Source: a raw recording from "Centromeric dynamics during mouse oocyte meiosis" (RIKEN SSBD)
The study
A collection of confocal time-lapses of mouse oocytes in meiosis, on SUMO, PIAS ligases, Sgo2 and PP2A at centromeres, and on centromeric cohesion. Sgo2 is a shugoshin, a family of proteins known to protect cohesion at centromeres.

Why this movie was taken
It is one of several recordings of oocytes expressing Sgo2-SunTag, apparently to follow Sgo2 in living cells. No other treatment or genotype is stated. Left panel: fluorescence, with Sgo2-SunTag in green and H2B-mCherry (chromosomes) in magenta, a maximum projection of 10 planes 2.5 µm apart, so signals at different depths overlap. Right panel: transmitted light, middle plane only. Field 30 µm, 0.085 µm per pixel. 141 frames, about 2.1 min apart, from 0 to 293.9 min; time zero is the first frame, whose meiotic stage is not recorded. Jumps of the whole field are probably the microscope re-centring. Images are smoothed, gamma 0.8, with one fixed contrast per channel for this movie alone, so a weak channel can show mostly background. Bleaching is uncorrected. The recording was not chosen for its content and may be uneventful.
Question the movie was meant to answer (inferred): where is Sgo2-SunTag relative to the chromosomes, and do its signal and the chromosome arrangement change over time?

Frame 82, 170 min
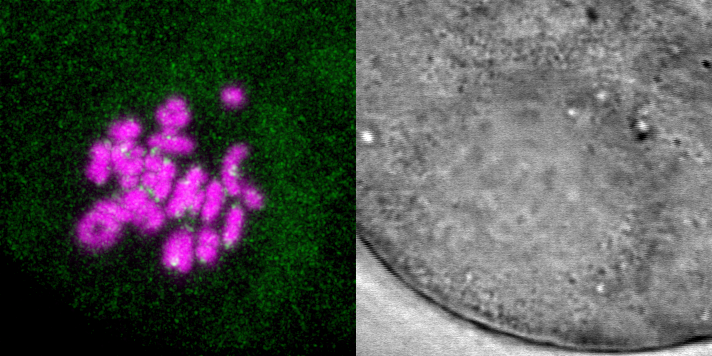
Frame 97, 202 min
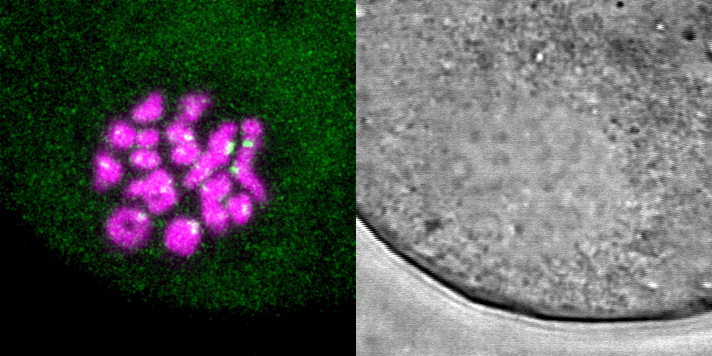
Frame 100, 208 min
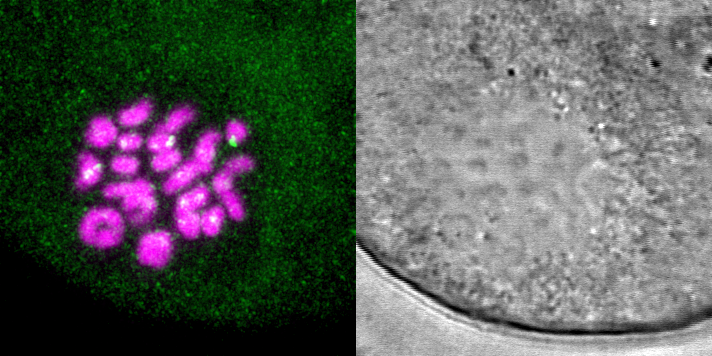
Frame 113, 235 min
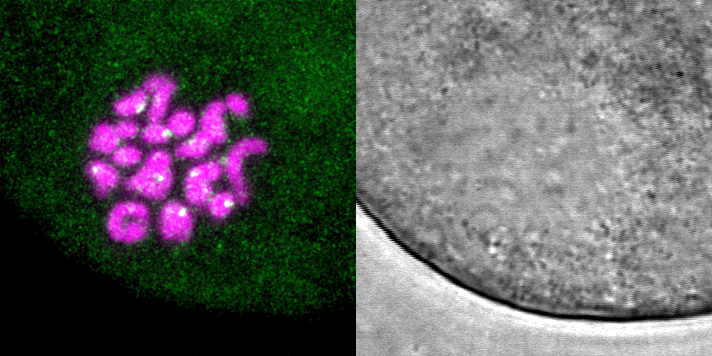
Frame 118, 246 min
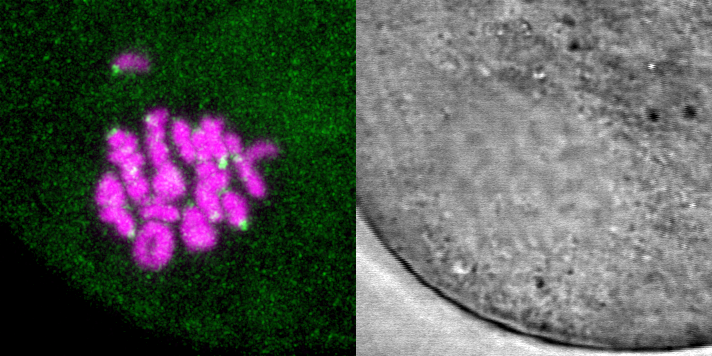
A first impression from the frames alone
Two small unaligned chromosomes, each showing one Sgo2-marked tip, as if one small homologue pair is unpaired. Seen: a small body stands clear of the set at 168-193 min and a small body again does so at 244-294 min. A second one sits at the rim at 202-235 min and on the opposite flank at 277-281 min. Both are among the smallest chromatin bodies, and each shows at most one distinct Sgo2-SunTag spot, at 277-281 min on opposite-facing tips. Known: an achiasmate pair gives two univalents, each with one terminal centromere pair, and 21 bodies instead of 20. Inference: an unpaired small homologue pair. The count of 20-21 neither proves nor excludes this.

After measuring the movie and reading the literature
One small chromosome pair is probably unpaired
In one filmed mouse egg cell, two very small chromosomes wander separately at the edge of the main group. Their number, size and single centromere-end spots suggest one small pair that is not joined, a kind of error already known in egg cells.

Mouse oocytes enter the first meiotic division with 20 bivalents, each two homologues joined by crossovers. Mouse chromosomes are telocentric, so a bivalent carries centromeres at two ends and an unpaired homologue (univalent) at one (established knowledge). The first reader suspected one small unjoined pair. I find this likely in one oocyte of the four filmed.

The limits first. The z-stacks were not available, so the count was not tested in 3D. An automatic count ranged from 16 to 21 both here and in sister oocyte L12, and does not decide. Late in the movie the small bodies overlap in relative size with L12's smallest bivalent. L12's greater saturation can also favour my reading.

Two small bodies are visible together at frames 65-68, 73-78 and 133-135, close at first and later on opposite flanks. In the flattest frames I count 21 bodies, against 20 in L12. That count needs one long body to be two; at raised contrast it shows two parts in frames 63-66 and 75-78. Each small body covers about 2.1 µm², against 3.4-3.6 for the next smallest. Isolated, they hold a median 0.36-0.44 of the mean share of projected H2B, while L12's smallest is mostly 0.49-0.56, with overlap.

The strongest test is Sgo2. In frames 115-141, 0 of 28 isolated small-body measurements show two strong ends; in the same frames 52 of 114 bodies in the plate do, as do 8 of 12 isolated bodies in L12. Neighbouring spots inflate the plate figure, repeated frames are not independent, and a looser filter found one two-ended case in 20 earlier measurements.

The state predates the stated window: a small free body exists at frames 43-46 and one like it at 9-12. No bivalent was seen to split, so its origin is untested.

No other movie repeats it clearly. L12 looks normal, L1 is too late, and L21 has unaligned chromosomes, some resembling bivalents, yet divides. This oocyte does not divide in 294 min, but linking that to the univalents is speculation.

I give an unpaired small pair about 80% and two misaligned small bivalents about 12%. Independently moving univalents in live mouse oocytes are already described (PMC4507009), so this is one more case, useful mainly as an annotation: Sgo2 measurements from this cell probably include univalent centromeres.

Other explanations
1. Two small intact bivalents, misaligned: about 12%. FOR: if the long body is one chromosome the count is 20; late H2B or area shares reach those of L12's smallest bivalent. AGAINST: the long body shows two parts in frames 63-66 and 75-78; 0 of 28 late measurements show two Sgo2 ends.
2. An extra small chromosome plus a small bivalent, or univalents from two different pairs: about 5%. FOR: homology and total DNA are unknown. AGAINST: similar sizes and first seen close together; 19 + 2 is the simplest count.
3. Fragments or single chromatids: about 2%. FOR: size cannot exclude them. AGAINST: terminal Sgo2 focus and rod shape.
4. Projection or imaging artefact: about 1%. Overlap could hide bodies or a second spot lying behind, and spacing of 2.5 µm blurs depth; but the bodies stand clear of the set for dozens of frames in changing orientations. Saturation is 3-17% of chromatin pixels here in the sampled frames from 66 on and 13-35% in L12 before anaphase, which can raise L12's smallest share and so favours my reading.

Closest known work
PMC4507009 (opened passages; Sakakibara et al. 2015), the nearest: live mouse oocytes with a kinetochore marker and H2B-mCherry; bivalents hyperstretch and separate into univalents that move independently; 3D scoring of fixed oocytes found univalents in aged and not in young oocytes; Sycp3-null univalents behave alike. Same: two half-bivalent-like bodies moving independently in meiosis I. Differs: Sgo2-SunTag marker, age unknown, no hyperstretching, separation or segregation seen. Left as new: only one more example, with Sgo2 on the single end.
PMC3898714 (opened passages): many univalents in Mlh1-null oocytes cause checkpoint arrest, while rare achiasmate chromosomes are said not to affect the division. Differs: one pair here, start stage unknown, no checkpoint readout.
PMC4755749 (abstract only): bivalent disintegration with age in human oocytes.
PMC5612927 (abstract only): Sgo2 at centromeres in mouse meiosis I; abstract does not mention univalents.

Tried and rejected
Automatic counting with distance-map maxima: not decisive, 16-21 in both movies. Hand-seeded watershed: usable for size, not for counting; it split the long body badly in frame 74.
First same-movie bivalent control (isolated bodies only): 2 of 10 two-ended over all frames, 0 of 4 late, but at least three of those four match the small body itself in frames 123, 125, 126. Replaced by touching bodies cut by watershed.
L1 bodies as a one-ended control: 0 of 52 had any signal, probably because the selected bodies lay outside the oocyte; unusable.
Search for a bivalent splitting in the movie: none seen; a small free body is present by frames 9-12.

